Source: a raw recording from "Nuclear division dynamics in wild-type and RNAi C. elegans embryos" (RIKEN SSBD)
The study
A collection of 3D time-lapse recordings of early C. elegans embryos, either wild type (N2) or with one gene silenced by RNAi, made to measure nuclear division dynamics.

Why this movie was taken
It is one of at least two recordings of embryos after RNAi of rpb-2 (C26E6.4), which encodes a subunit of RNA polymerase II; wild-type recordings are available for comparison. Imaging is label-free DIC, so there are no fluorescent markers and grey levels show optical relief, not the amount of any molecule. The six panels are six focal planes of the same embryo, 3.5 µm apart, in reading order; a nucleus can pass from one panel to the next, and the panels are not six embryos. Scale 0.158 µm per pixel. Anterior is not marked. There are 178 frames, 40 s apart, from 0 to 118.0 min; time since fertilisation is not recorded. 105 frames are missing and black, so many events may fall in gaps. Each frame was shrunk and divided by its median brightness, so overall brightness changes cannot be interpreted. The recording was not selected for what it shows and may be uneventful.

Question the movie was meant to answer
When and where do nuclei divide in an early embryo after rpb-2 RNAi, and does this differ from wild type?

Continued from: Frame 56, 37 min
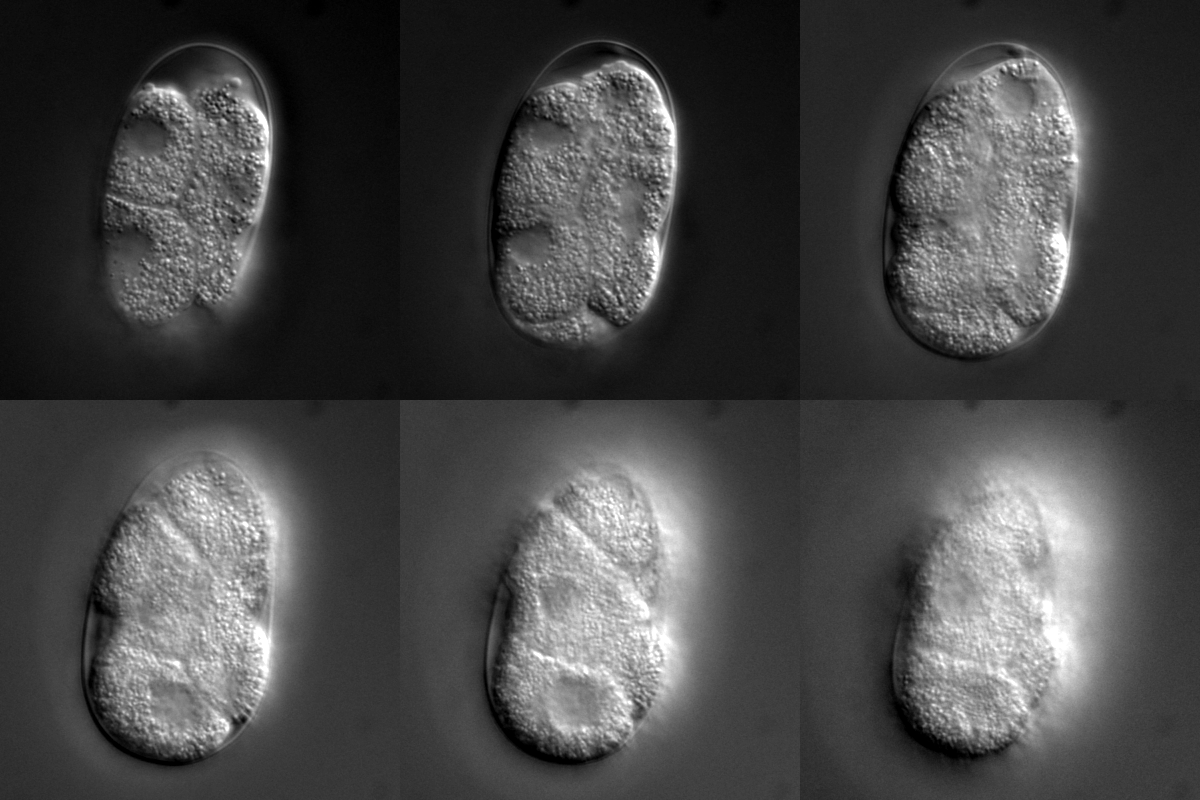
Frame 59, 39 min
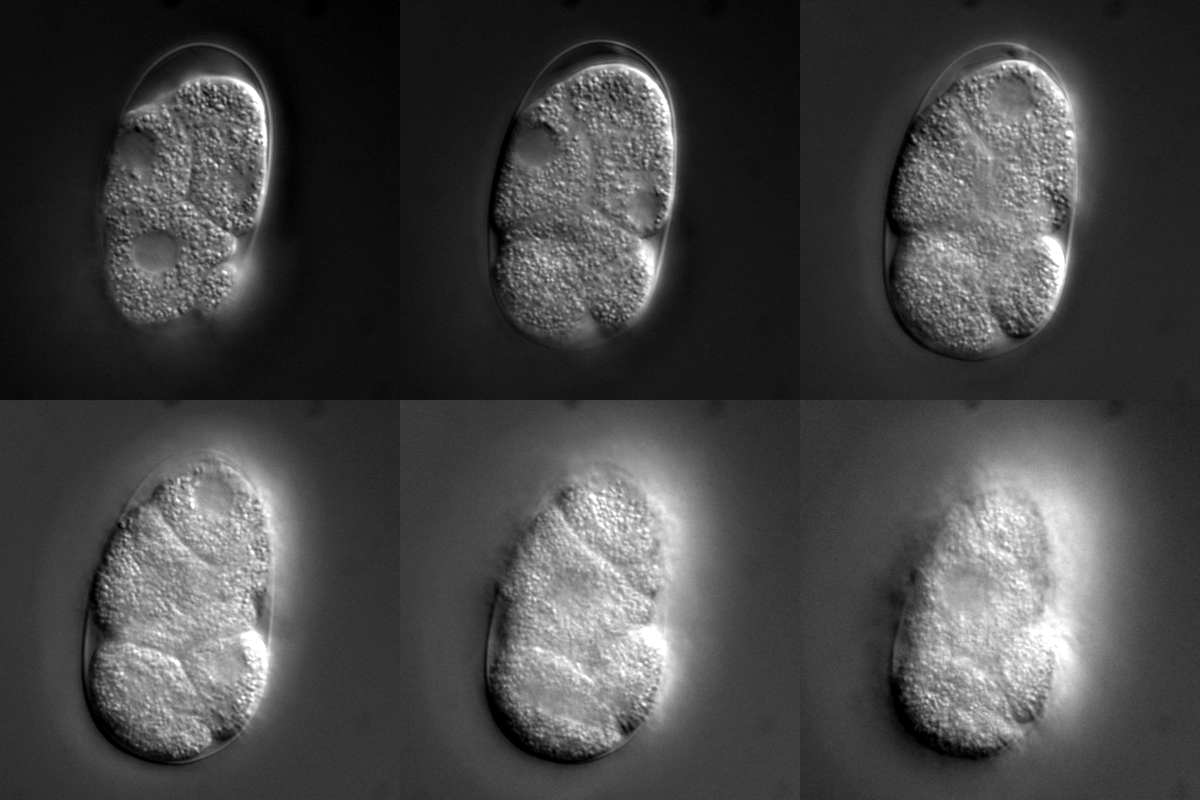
EMS has completed division, and P2 has entered mitosis last, bringing the embryo to seven cells with the wild-type order intact. A wall and ventral cleft now separate MS, anterior with a small smooth nucleus near the ventral surface, from E, a rounded cell beside P2 with a vaguer clear zone in a deeper plane. This supports lengthwise EMS division. In a shallow plane a lobe, probably of ABpr, reaches the ventral side between the daughters.

P2's round nucleus has become a diffuse clear zone elongated obliquely across the cell from dorsal to ventral, so its envelope has probably broken down and its spindle is assembling. That axis would suit wild-type division into C and P3. P2 has also rounded away from its neighbours, consistent with mitotic cortical stiffening.

ABpr's nucleus has enlarged and moved inward, as interphase import would predict. *rpb-2* RNAi shows no obvious effect yet. E's own cycle may not reveal one either: in other work the long cycle that depends on zygotic *wee-1.1* appears only in E's daughters, Ea and Ep [PMC4152275].

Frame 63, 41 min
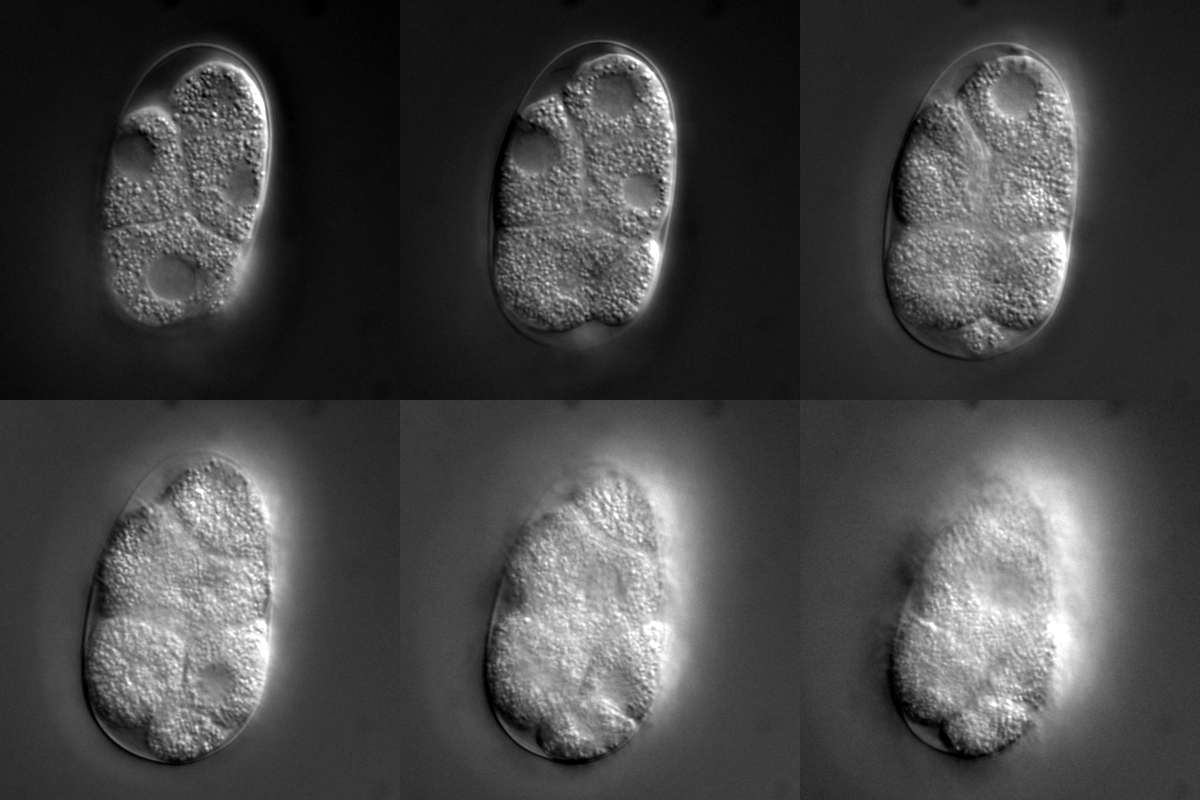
The germline cell P2 has divided, taking the embryo to eight cells and completing the wild-type order of AB daughters, EMS, then P2. At 40 min a cleft cut into P2's posterior margin. By 41 min it separates a large dorsal cell, C, from a small one, P3, at the posterior tip, although their nuclei are not yet clearly resolved. The unequal furrow fits the oblique axis seen earlier. P3 lies against E, where wild-type MES-1/SRC-1 signalling normally directs the germline daughter.

E has finished exiting mitosis: its vague zone has become a round nucleus in a middle plane, and MS's nucleus is now sharp.

ABal's nucleus has enlarged and shifted to shallower planes as a cleft opens between ABal and ABar. ABpl's deep nucleus has moved ventrally. These shifts could be left-right rearrangement or slight rolling of the whole cell group.

*rpb-2* RNAi has therefore not visibly altered division order or P2's asymmetry. Maternal products would be expected to carry these cycles, E's included; the cycle known to need zygotic transcription is that of E's daughters.

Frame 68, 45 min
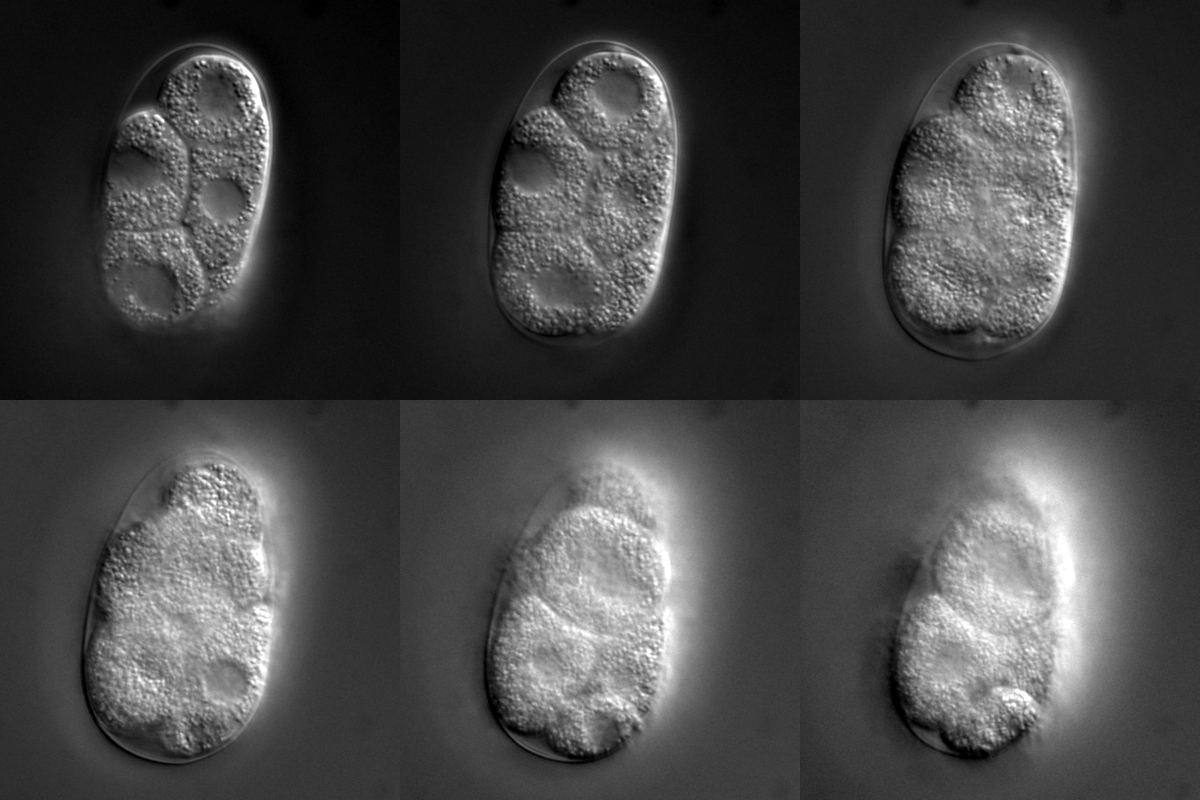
The eight cells are between divisions, and the four AB granddaughters look closest to mitosis. ABpr's nucleus has swollen markedly and moved posteriorly, while ABal, ABar and ABpl also hold large nuclei. Their cell bodies have become rounder, cutting clefts between neighbours and giving ABpl a convex wall against C. Rising cortical tension is the likely cause. The nuclei remain visible, so envelope breakdown is not yet clear.

C has finished leaving mitosis: its smooth nucleus now shows in the deep planes. P3's nucleus remains uncertain. E keeps a round nucleus, so its lag behind AB cannot yet be called normal or shortened.

Cells are also shifting across the depth. MS's nucleus has risen to the shallowest plane and moved inward, and ABal has risen too, while P3 has left the middle plane for deeper, more ventral ones. If shallow is right, MS's shift matches wild-type left-right skewing, though rolling could contribute. *rpb-2* RNAi still shows no visible defect.

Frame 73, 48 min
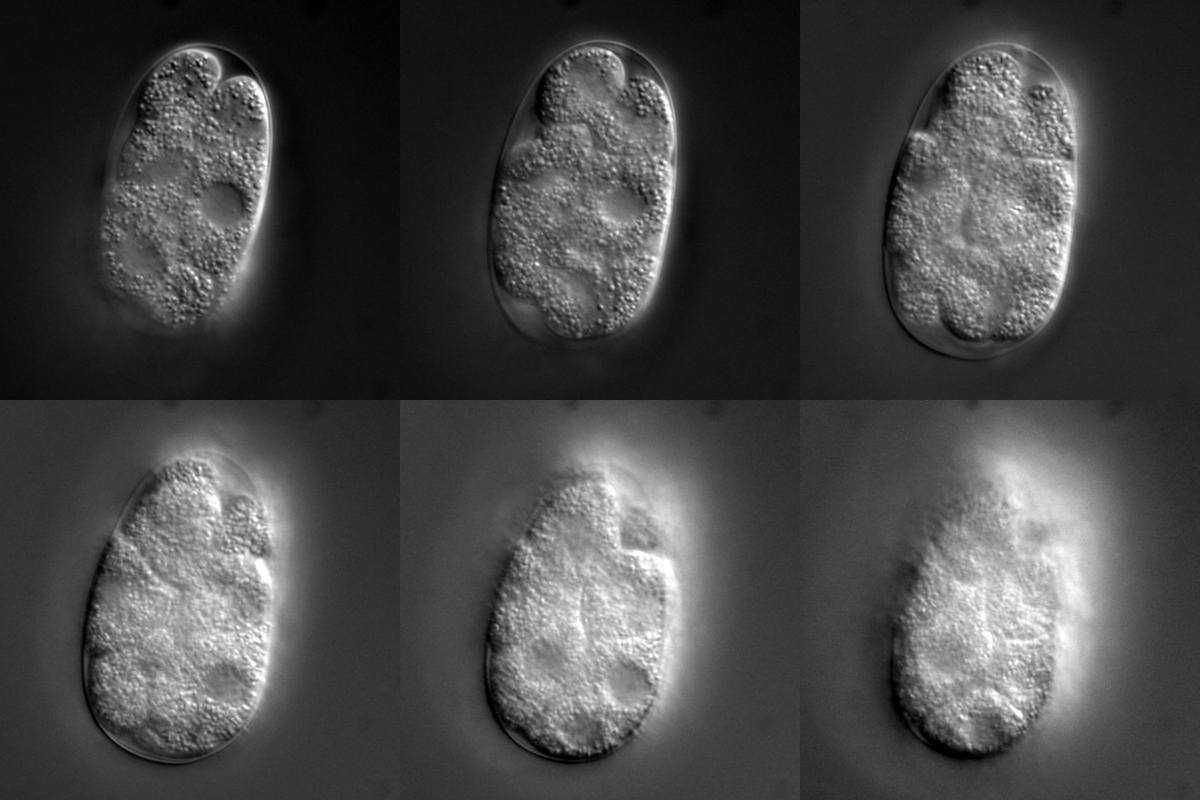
The four AB granddaughters have gone through mitosis as a group while MS, E and C wait, bringing the embryo towards the 12-cell stage. At 46 min the ABal, ABar and ABpr nuclei were less distinct, consistent with approaching envelope breakdown. By 48 min a cleft splits ABal's anterior end into two lobes, and ABpr's nucleus has given way to separate clear zones, with a posterior lobe pushed toward the pole. ABar now bulges dorsally, and a new lengthwise wall in the deep planes probably divides ABpl, but not every daughter can be assigned.

The AB cells last divided about 14 min earlier. Their shared timing is expected of sisters that inherited similar maternal cell-cycle machinery.

MS's nucleus is round and larger, E's is intact and slightly deeper, and C's remains visible. E has therefore not divided with the AB cells. Its expected delay behind MS at this stage is only a minute or two, and it is probably set by maternal factors.

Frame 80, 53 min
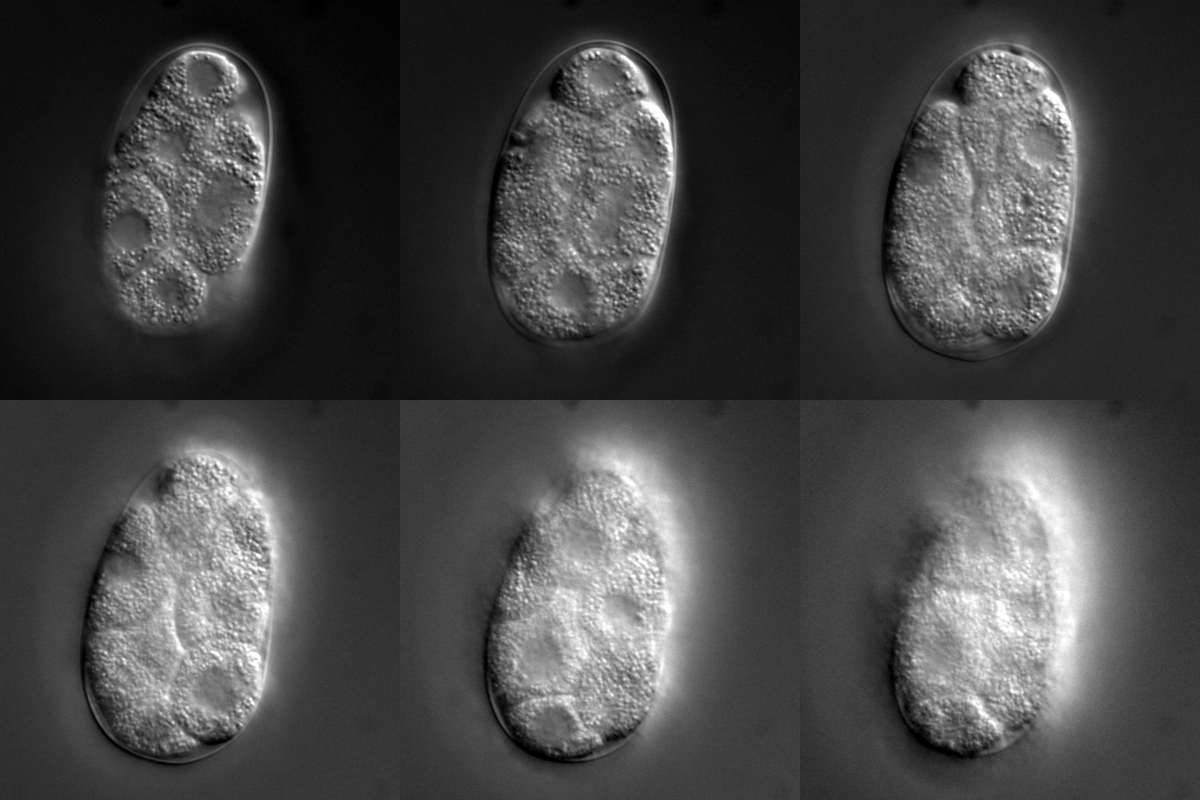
The AB daughters have returned to interphase while MS has now entered mitosis ahead of E. Several smooth AB nuclei had re-formed by 49 min, and by 53 min they are larger and more widely separated, supporting completion of the AB round and a 12-cell embryo. These cells have flattened together, closing the deep anterior-ventral cleft, probably as cortical tension relaxed and adhesion spread.

MS's nucleus was round and sharp at 49-50 min but has given way to an elongated clear zone running lengthwise, probably after envelope breakdown with a spindle forming. E keeps a large round nucleus. C's nucleus is swollen and less distinct, perhaps nearing mitosis, while P3's is now clearly resolved beside C.

MS before E is the wild-type order, so *rpb-2* RNAi has not abolished this difference. In wild type the marked, transcription-dependent lengthening comes in E's daughters, Ea and Ep, whose cycle lasts about 42 min against 22-24 min for the MS daughters [PMC4152275].

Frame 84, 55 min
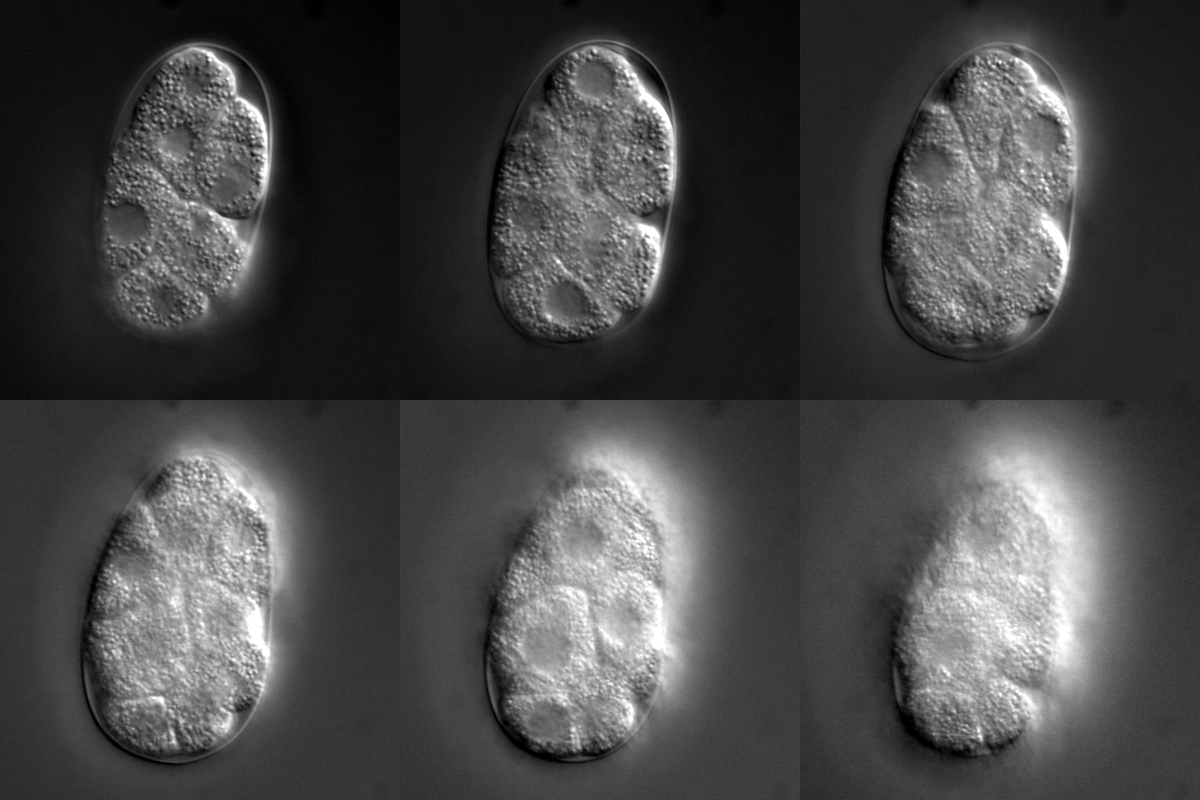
MS has divided, and E appears to have followed it into mitosis, so the wild-type order seems intact. A deep ventral cleft now cuts across the place where MS's lengthwise clear zone lay. In the shallow planes it separates an anterior lobe with a clear nuclear zone, probably MSa, from a posterior lobe, probably MSp. This supports an anterior–posterior spindle and a furrow that formed quickly, within about three minutes.

E's large round nucleus has disappeared from its middle plane, consistent with envelope breakdown. Its granular territory now extends between the ventral flank and a deep lobe beside P3, so it may already be separating into Ea and Ep, but two daughter nuclei are not resolved.

C remains undivided, with a rounder body and a faint nucleus, which fits approaching mitosis as cortical tension rises. P3 also lags, while AB nuclei stay large and round in interphase.

These divisions probably still run on maternal stores, and *rpb-2* RNAi shows no clear defect. The coming Ea/Ep cycle will be more telling.

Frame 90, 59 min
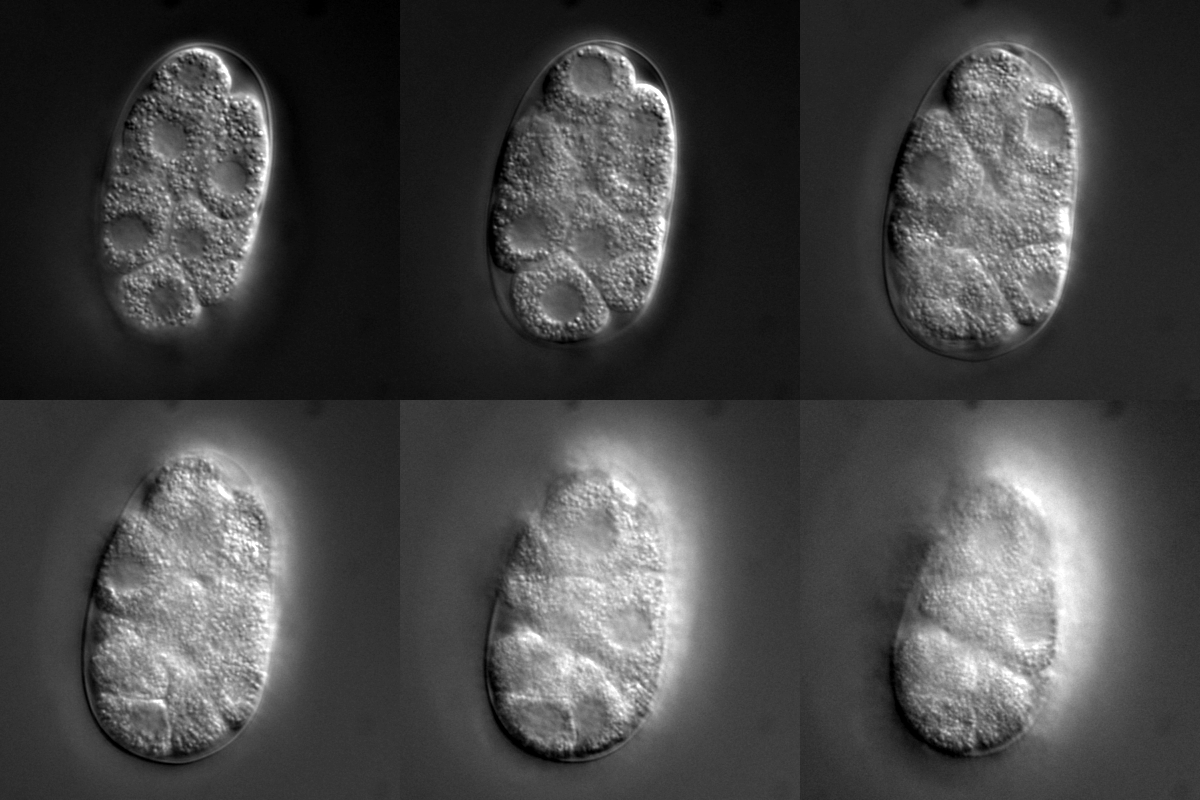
C has probably divided after MS and E, while the AB daughters prepare for their next mitosis. At 56 min C was still one rounded deep dorsal cell with a faint central nucleus. By 59 min that outline and nucleus are gone, and nucleus-poor territories occupy the posterior-dorsal middle and deep planes, with a deep oblique wall along their anterior side. These are probably Ca and Cp leaving mitosis, although the wall between them and their re-forming nuclei are not clear. P3 keeps its compact outline, so it still lags.

A smooth nucleus has appeared in a posterior ventral cell in a middle plane. It probably belongs to an E daughter, but MSp is possible. MSa and its neighbours have flattened together, closing the ventral cleft as cortical tension relaxes.

The posterior cell of the right AB group, probably ABprp, holds a large, sharp nucleus and has rounded away from the eggshell, suggesting approaching mitosis. The order remains wild-type-like; the Ea/Ep cycle is still untested.

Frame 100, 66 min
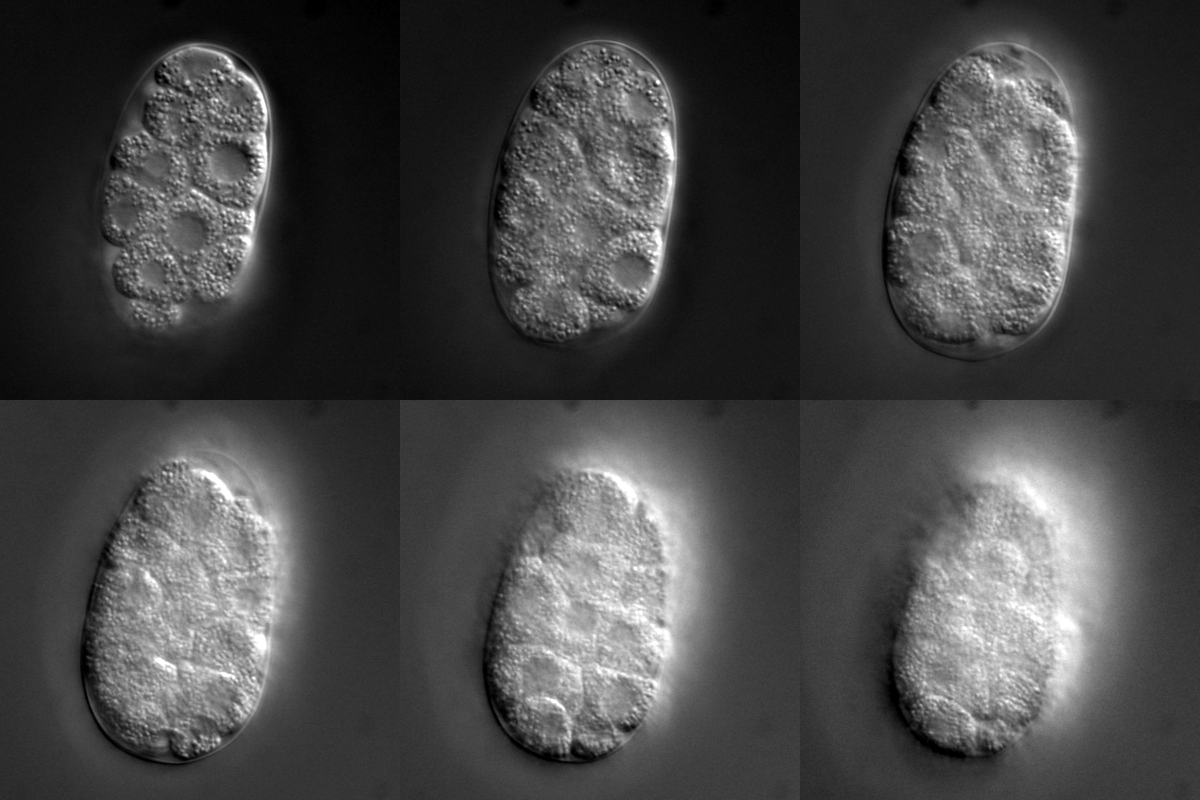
The AB lineage has gone through another near-synchronous mitosis, heading for 16 AB cells, while several slower cells stay in interphase. At 63 min the large AB nuclei were mostly still visible, though some had dimmed. By 66 min the anterior cell and the rounded posterior cell, probably ABprp, had each given way to smaller cells. The shallow planes hold more, smaller cells with small or faint nuclei, so most of these AB cells have probably left mitosis. This comes about 17 min after the previous AB round, against 14 min before, in keeping with normal gradual slowing.

Three large, sharp nuclei stand out: two in central and ventral cells, probably MSa and MSp, and one posterior ventral, now more likely an E daughter because it skipped the AB round.

Smooth nuclei in the deep posterior-dorsal cells, appearing by 63 min, support C's earlier division; P3's division is unresolved.

The E daughter remains ventral and undivided. *rpb-2* RNAi could still shorten its cycle, so whether it waits well behind MS is now the test.

